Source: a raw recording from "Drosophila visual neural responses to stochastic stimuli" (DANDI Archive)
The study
The authors image neurons of the motion-detection circuit in the optic lobe of living fruit flies viewing visual stimuli. They alter ion channel expression in single cell types to ask how the timing of excitatory and inhibitory inputs to the direction-selective T4 (light edges) and T5 (dark edges) cells relates to speed tuning.

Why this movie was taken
It is one recording of many, in a collection comparing visual responses of control and manipulated neurons; nobody chose it for what it shows, and it may be uneventful. This female fly carries RNAi against the potassium channel slowpoke in Tm3, a medulla neuron that excites T4. The single panel shows two-photon fluorescence (930 nm excitation) of GCaMP6f in Tm3, brighter when calcium rises. The clip lasts 59.69 s (195 frames, about 0.31 s apart), from raw frames 9051-9830 of 11577, four averaged per frame, so faster changes are blurred. Times assume 13 Hz; a header says 3 Hz, taken to be an error. Frames appear already motion-corrected, which can leave black margins and jumps; bleaching is uncorrected. Contrast is fixed. Horizontal stripes or uniform flicker are probably stray stimulus light. The stimulus during the clip, its times and the scale are not recorded; orientation may be rotated or mirrored.

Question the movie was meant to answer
Does Tm3 fluorescence change during the clip, and if so where, when and with what time course?

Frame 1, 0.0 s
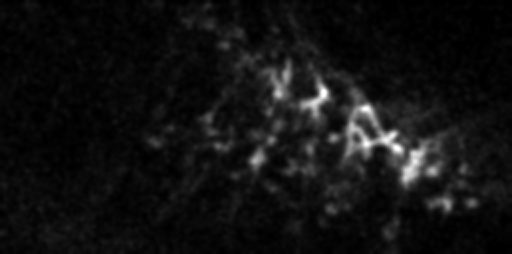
Tm3 neurons are columnar cells that repeat across the medulla, and here we see GCaMP6f in a slice through their neurites: thin branching processes and rounded swellings, probably synaptic boutons or neurites cut in cross-section, in a band across the tissue. In other work, lamina L1 cells hyperpolarize when light rises, which relieves inhibition through glutamate-gated chloride channels, so Tm3 depolarizes. Tm3 still responds when that channel is knocked down in Tm3 alone, so parallel routes, some GABAergic, contribute (PMC6845231). Calcium entry then probably drives acetylcholine release (PMC5413067) onto T4 dendrites in medulla layer M10, one of the excitatory inputs from which T4 computes the direction of moving light edges.

RNAi here targets slowpoke, the BK potassium channel that opens with calcium and depolarization and helps repolarize the membrane. Losing it could enlarge or prolong calcium responses, though knockdown strength cannot be judged here and this clip has no control.

At the start, a few neurites stand out, notably a looped, branching arbor, a neighbouring forked process and a V-shaped neurite beyond the fork, while many others are faint. That contrast could reflect resting calcium, ongoing responses, uneven sensor expression or how much of each neurite lies in the focal plane. One frame cannot separate these, so this is the baseline; brightening of the same neurites without movement would indicate calcium entry.

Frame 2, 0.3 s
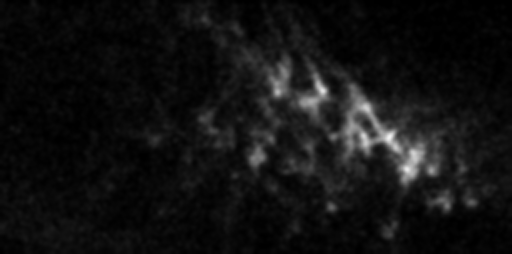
The Tm3 neurites probably moved slightly relative to the imaging plane over this third of a second, so their dimming is weak evidence for a fall in calcium. The looped arbor and its forked neighbour lose peak brightness, but they also change shape. Their edges soften, the loop's apex shifts along its outer arm, and the stretch of neurite leading into the apex becomes easier to see while the inner branches fade. Calcium leaving a fixed neurite would dim it without redrawing its outline. Brain movement, from muscle contraction or pulsation of the fly's head, would do both, and averaging four raw frames would add blur.

A real decline cannot be excluded, since GCaMP6f can lose much of its signal in a few tenths of a second once calcium is pumped out. No neurite clearly brightens in place, so there is no sign yet of a Tm3 response.

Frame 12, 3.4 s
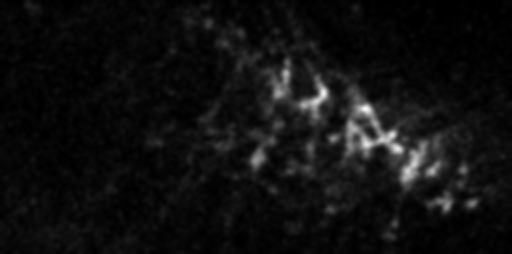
Tm3 neurites show no clear calcium response over these three seconds. The looped arbor, its forked neighbour and the cluster beyond keep much the same relative brightness, while all of them alternate together between crisp and smeared within a few tenths of a second. The loop's apex sharpens, softens and sharpens again, with its inner branches reappearing each time. This supports the earlier reading that the first dimming was mostly brain movement, since calcium leaving the cells would not blur every outline at once and then restore it.

A moving light edge would be expected to activate Tm3 columns one after another, and no such sequence appears. The cells may be near rest or only weakly driven, though small or very brief transients could be hidden by the movement and averaging. If they are near rest, slowpoke knockdown would probably have little visible effect, because BK channels open mainly during depolarization and calcium entry.

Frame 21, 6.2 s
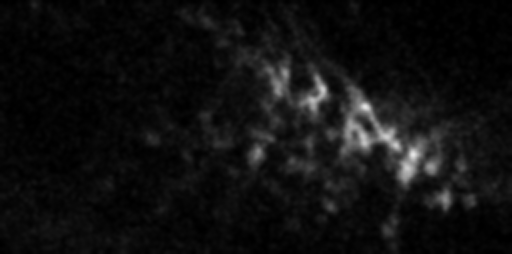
Tm3 neurons still show no calcium response that stands apart from movement. The looped arbor, its forked neighbour and the bouton-like cluster beyond it smear together, are crisp by 4.3 s, soften, are nearly as crisp again by 5.8 s, and have softened once more by 6.2 s. In the softened frames the short spur where the loop's arms meet shrinks, while the neurite leading into the apex stays visible. Falling calcium alone would not favour one stretch over another and then restore it, so the brain is probably being carried briefly away from the focal plane and back.

No column brightens and then decays, and none leads its neighbours. The persistent contrast between bright and faint neurites therefore looks more like differences in sensor amount, resting calcium or focal depth than a passing response, although a sustained calcium level could look the same. Nothing here yet tests how slowpoke knockdown shapes a response.

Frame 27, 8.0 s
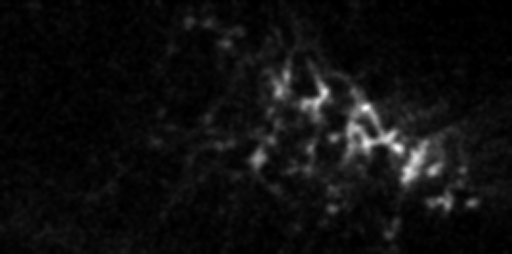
Tm3 neurons again give no calcium response that can be told apart from movement. The whole group of neurites smears at 7.1 s, is crisp at 7.4 s, softens at 7.7 s and is crisp again at 8.0 s. The bridge joining the loop's inner branches to its outer arm, and the short spur at that junction, blur and return with each cycle. Calcium clearance and re-entry would change brightness along a fixed outline, so repeated brain movement explains this better. It may come from muscle contractions or pulsation, but sampling every 0.3 s cannot give its true rhythm.

The elongated cluster beyond the loop looks brighter at 6.8 and 7.4 s than at 6.5 s, but its shape changes too, so I would not call this calcium entry. With no separable transient, the effect of slowpoke knockdown remains untested.

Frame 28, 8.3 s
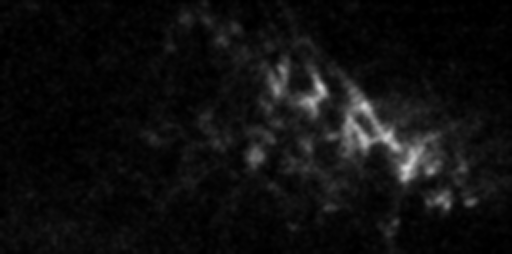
Tm3 calcium shows no separable change here; the neurites have most likely been carried through another brief brain movement. The looped arbor's apex and the swelling just past its arms' junction lose their sharp peaks, the loop narrows, and the spur at the junction shortens. Meanwhile the neurite leading into the apex shows more clearly, and a thin process beside the elongated cluster comes into view. A fall in calcium could dim the swellings, but it would not reshape the loop or reveal neighbouring processes.

The same combination, a softened apex with a clearer lead-in neurite, appeared at 0.3 s, so the tissue may be returning to a similar displaced position. Small swellings fade most, probably because a slight shift in depth or smearing costs them more signal than it costs a long neurite. A small calcium decline could still be hidden beneath this, and nothing yet bears on slowpoke knockdown.

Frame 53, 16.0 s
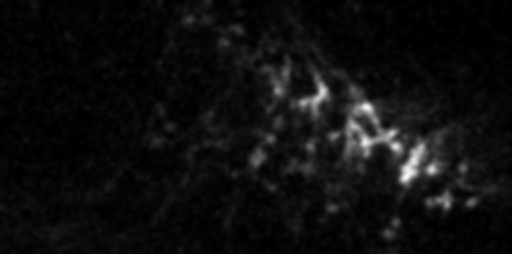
Tm3 signal in the V-shaped neurite beyond the fork is falling slowly, while the brain movement that carries the loop and cluster in and out of focus continues. The looped arbor's apex, bridge and spur are crisp at 9.5 and 10.8 s, smeared at 12.3 and 13.5 s, and crisp again by 14.8 s. Comparing only crisp moments, the loop keeps its brightness to within about a tenth, but the V-shaped neurite drops from about three quarters of its 0 s level at 8.0 s to under 60% at 16.0 s. It holds nearly the same outline, and the fork fades less.

A fall confined to one end of the tissue with outlines preserved is what calcium declining from an earlier, raised level could produce. A slow tilt carrying that end out of the plane could do the same, and bleaching should not be so uneven.

The elongated cluster looks strongest and most continuous at 16.0 s, when the apex is no brighter than before, but its outline also shifts. It would need to persist or decay in place to count as a response, so the slowpoke knockdown's effect remains untested.

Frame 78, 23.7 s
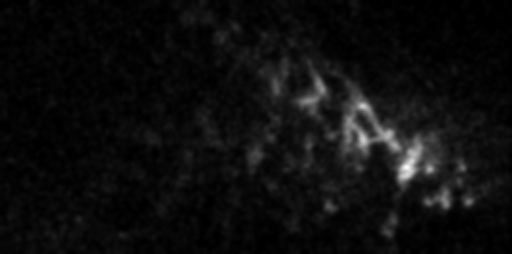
Tm3 signal keeps draining from the V-shaped neurite beyond the fork, which by 22.5 s is at about a third of its starting level in crisp frames. The fork falls to about 65% and the loop to about three quarters, so the loss fades with distance from the V. The outlines survive early on, as a falling calcium level would allow, but the V's shape is by now altering, so slow tilt or a depth shift must be part of it. Bleaching alone would dim all of them alike.

The elongated cluster I flagged at 16.0 s escapes this loss. It smears and dims at 17.2 s along with the loop and fork, then regains brightness, mostly in its lower end, from 19.7 s onward. GCaMP6f reporting a single burst of calcium entry would be expected to decay along a fixed outline, so the cluster's earlier strength was more likely a matter of focus, although calcium that stays raised is not ruled out.

At 23.7 s the loop's apex is softer, its spur is blurred into the junction and the lead-in neurite is clearer, as at 0.3 and 8.3 s, suggesting the tissue has revisited that displaced position. No fast rise and decay appears, so slowpoke knockdown's effect remains untested.

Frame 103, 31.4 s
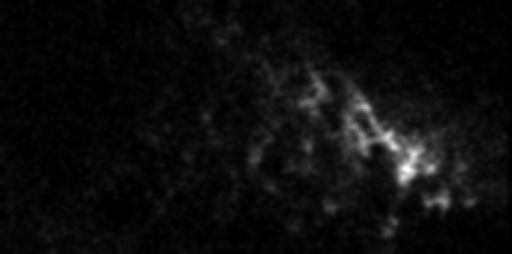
Tm3 signal begins a slow climb at the cluster end of the tissue while the other end stays low. The bouton beside the elongated cluster jumps by about a third at 26.2 s and partly falls back. From about 27 s the swelling just past the loop's junction gains roughly 30% and the cluster about 10% over their 23.7 s levels. Both hold those gains at 31.4 s although the arbor has smeared, so crisp focus alone does not explain them.

The loop does not share the rise: its apex and arms sharpen at 26.2 and 28.9 s, yet their total signal stays at about three quarters of the starting level. The fork and V-shaped neurite fall a little further. Sustained calcium entry into terminals near the cluster could raise them. But a gain at one end of the tissue beside a loss at the other is also what a slow tilt would do, one end entering the plane as the other leaves it.

At 31.4 s the cluster also changes shape, broadening toward the neighbouring bouton and the junction, so I lean toward depth while keeping a modest calcium rise open.

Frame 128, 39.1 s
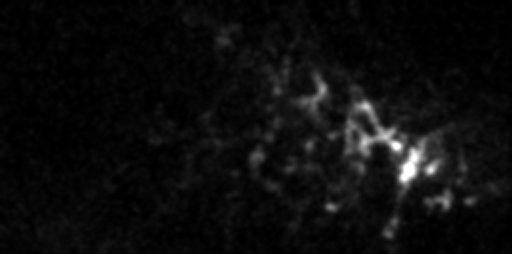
The elongated Tm3 cluster continues the climb it began near 27 s, and remains a candidate calcium rise that a depth shift could also explain. Movement continues, with the arbor crisp at 33.8 and 39.1 s and smeared at 32.6 and 35.1 s. Between the two crisp moments, the cluster and the swelling just past the loop's junction brighten by about a tenth with broadly similar outlines, while the loop's apex dims slightly. The cluster is also brighter in the softened frame at 37.8 s than at 35.1 s, so sharper focus alone does not account for its gain.

Sustained calcium entry into terminals of one cell could build over these seconds, leaving neighbours unchanged. However, a thin process linking the cluster to a more distant swelling gains even more, by about half between the same two crisp moments. It may belong to the same active neuron, or a tilt of the tissue may be bringing it into focus while the apex leaves. Decay along a fixed outline would favour calcium; without a control, neither reading reveals the effect of slowpoke knockdown.

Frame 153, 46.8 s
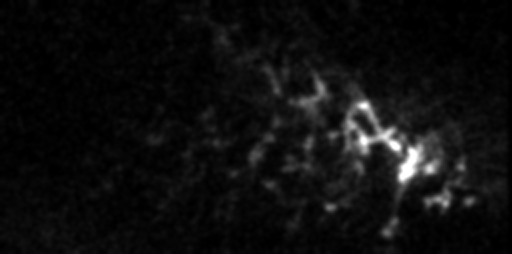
One Tm3 process now shows a small rise and decay that movement does not account for. A bouton on the deeper side of the fork brightens from about 41 s, gains roughly half by 42.5 s, holds until 43.7 s and is nearly back by 45 s. The chain of small swellings leading from it to the fork rises with it, and the fork itself gains slightly, peaking a little earlier. The gain traces a continuous strand, persists through smeared and crisp frames and leaves the swellings beside it unchanged. Calcium probably rose along one neurite; a local depth change is possible but would have to follow that strand. The slow plateau suggests sustained or repeated entry more than one brief burst.

The cluster behaves differently. By 44.3 s the loop is well resolved again, yet the cluster is about a tenth dimmer than at 39.1 s. From 44.3 to 46.8 s the cluster, the swelling past the junction and the loop's apex and inner branch point brighten by 15 to 20% with broadly similar outlines, while the fork does not. Calcium entering co-driven neurites could do this, but so could better focus there, since edges also tighten. Slowpoke knockdown's contribution remains unknown.

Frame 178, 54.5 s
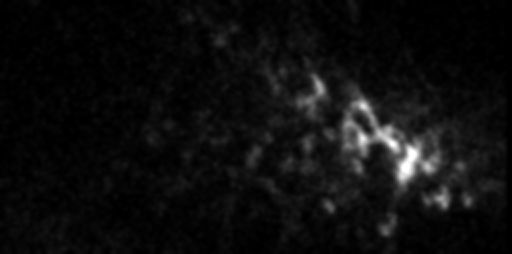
The Tm3 cluster does not show the decay that would have marked its brightening at 46.8 s as a discrete calcium transient. It dims at 49.2 s, but so do the loop and forked neighbour as the whole arbor smears. All are largely restored by 50.5 s, so movement is the simpler cause. At the crisp moments of 52.0 and 53.2 s the cluster is about as bright as at 46.8 s, and the thin process to the distant swelling is visible again.

GCaMP6f would normally follow a single burst of calcium back down well within these seconds. My candidate fluctuation therefore now looks more like changing focus, although repeated or sustained calcium entry could also hold the signal up. From 50.5 to 53.2 s the cluster fills out while the loop's apex becomes slightly less prominent, as a small tilt could produce. By 54.5 s the arbor has softened together again, with the spur and bridge blurring. Slowpoke knockdown's effect on response decay remains untested.

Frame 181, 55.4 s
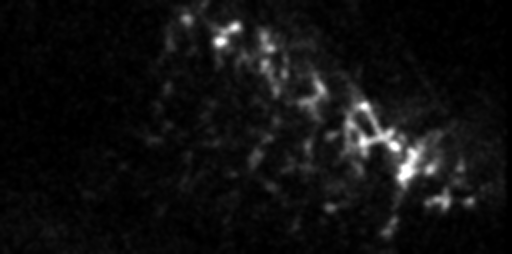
Tm3 neurites beyond the forked neighbour, away from the loop, now give the clearest calcium rise of the clip. A pair of joined swellings, a nearby chain of swellings and one more distant swelling were faint at 54.8 s, began to brighten at 55.1 s even though the tissue was smeared, and stand at about five to seven times their earlier level by 55.4 s. The V-shaped neurite, low since its slow decline, brightens too, by about 70%. The chain nearest the V had already made a third of its rise at 55.1 s, the joined pair less and the most distant swelling hardly any. The loop, fork and cluster look much the same in the crisp frames at 54.8 and 55.4 s, so a shared focus change is unlikely to explain it.

Neighbouring Tm3 cells, or branches of a few, were probably depolarized almost together, opening voltage-gated calcium channels within about 0.6 s. A local brightening in their part of the visual field could do this by releasing L1-driven inhibition, but the stimulus is unknown. These neurites evidently carry working sensor, so their earlier faintness probably reflected low calcium, not just sensor amount or depth as I favoured at 6.2 s. Their decay will matter next, although without a control it cannot isolate slowpoke's role.

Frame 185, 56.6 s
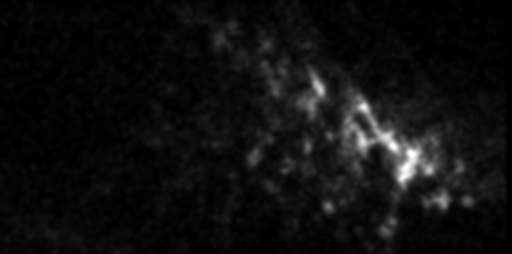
Calcium in the recently activated Tm3 neurites falls back over about 1.2 s, completing the clip's largest rise and decay. The joined swellings, the chain and the most distant swelling dim stepwise from 55.4 s. At 56.3 s, with the loop and fork again well resolved, the most distant swelling is back to its earlier level, while the joined pair keeps about a sixth of its gain and the chain a quarter. By 56.6 s the pair is near baseline. Recovery along a kept outline makes local tilt less likely and supports a calcium transient.

Once depolarization ended, calcium channels probably closed while pumps and exchangers cleared calcium. The joined pair loses half its gain in about 0.5 s, a figure that includes GCaMP6f's own kinetics, frame averaging and any continuing input, so it cannot show whether slowpoke knockdown slowed repolarization.

The distant swelling, last to rise, is the first to recover, and the chain lasts longest. Brief activity at one end and longer activity nearer the V would fit, but differences of one or two frames do not establish a travelling response. The fork brightens only slowly and stays up, so it does not clearly belong to this transient.

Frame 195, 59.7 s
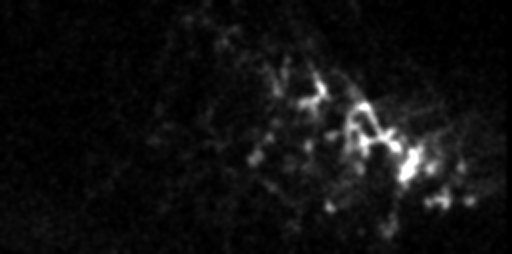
Calcium in the Tm3 neurites beyond the forked neighbour stays low after their transient. The joined swellings, chain and distant swelling do not stand out again, even at 57.5, 58.2 and 59.7 s, when the loop and fork are crisp. This supports a real rise and decay at about 55 to 57 s, because defocus should not keep them faint while the rest of the arbor is sharp. Whatever drove them did not visibly recur within three seconds.

The loop, fork and elongated cluster smear at 57.2 s and partly at 59.1 s, then recover. In the last second something more happens: between 58.2 and 59.7 s, both crisp, the fork gains about a third, the loop about a fifth and the V-shaped neurite about 40%, with their outlines kept, while the cluster gains under a tenth. The fork is then back near its level at the start of the clip. Calcium could be rising again in these neurites, or the tissue could be tilting back, and the clip ends before a decay could tell.

The transient's local extent and failure to repeat leave open whether vision or spontaneous activity caused it, and without stimulus timing or a control it cannot show what slowpoke knockdown changed.

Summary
Tm3 neurons relay brightening to T4. In other work, light relieves glutamatergic and GABAergic inhibition in this pathway (PMC6845231), Tm3 depolarizes, calcium enters, and cholinergic output reaches T4 dendrites. GCaMP6f reports that calcium here, in neurites carrying RNAi against slowpoke.

Repeated brain movement smears and restores the loop, fork and cluster together, as at 7.1 to 8.0 s, and hides small changes. Beneath it, signal drifts slowly. The V-shaped neurite beyond the fork loses about two thirds of its signal by 22.5 s, and the fork and loop lose less, while the cluster climbs from about 27 s to roughly 1.4 times its starting level (understated where it reaches the display ceiling). Tilt or slow calcium changes could do this.

Two faster events stand out. From 41 to 45 s, a deep bouton and the strand joining it to the fork rise by about half and recover. At 55.1 to 55.4 s, neurites beyond the fork rise five- to sevenfold, then decay by about 56.6 s while the loop and cluster hardly change.

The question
Yes, in part. Tm3 fluorescence shows one strong local transient, in the joined swellings, nearby chain and most distant swelling beyond the fork. It rose within about 0.6 s, and the joined pair lost half its gain in about 0.5 s, figures limited by sampling, averaging, movement and sensor kinetics. A smaller, slower one, along one strand at 41 to 45 s, is probable. The slow trends and the final-second brightening of fork, loop and V are real changes in signal, but their cause is unresolved.

Four other Tm3 recordings from this collection, two from controls and two from knockdown flies, show the imaged Tm3 layers brightening together repeatedly, about two- to fourfold. Nothing like that happens here, so this patch was probably not being driven by such a stimulus. Knockdown does not abolish those responses. Without stimulus times, neither transient can be called visually evoked, and neither shows what slowpoke knockdown changed.

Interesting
1. *Local activation.* Only some neurites responded at 55.4 s, the chain nearest the V slightly first and the most distant swelling last to rise and first to recover. A small bright stimulus may have crossed their part of visual space, or they may have depolarized spontaneously. I am sure of the transient, unsure of its cause and order. Receptive-field mapping, faster imaging and dark recordings would separate these.

2. *One strand.* The deep bouton, its strand and the fork also share the slow decline and the rise at the end, so they may belong to one Tm3 cell whose calcium changes over seconds. Confidence is moderate. Sparse labelling would show whether they are one cell.

3. *Opposite slow trends.* The V loses signal early with its outline kept, which suits calcium recovering from activity before the clip, yet losses and gains lie at opposite ends of the tissue, as tilt would give. Confidence is low. Earlier raw frames, volumetric imaging and a calcium-independent red marker would test this; only if it is real would comparing control and knockdown flies ask whether slowpoke loss favours sustained calcium.

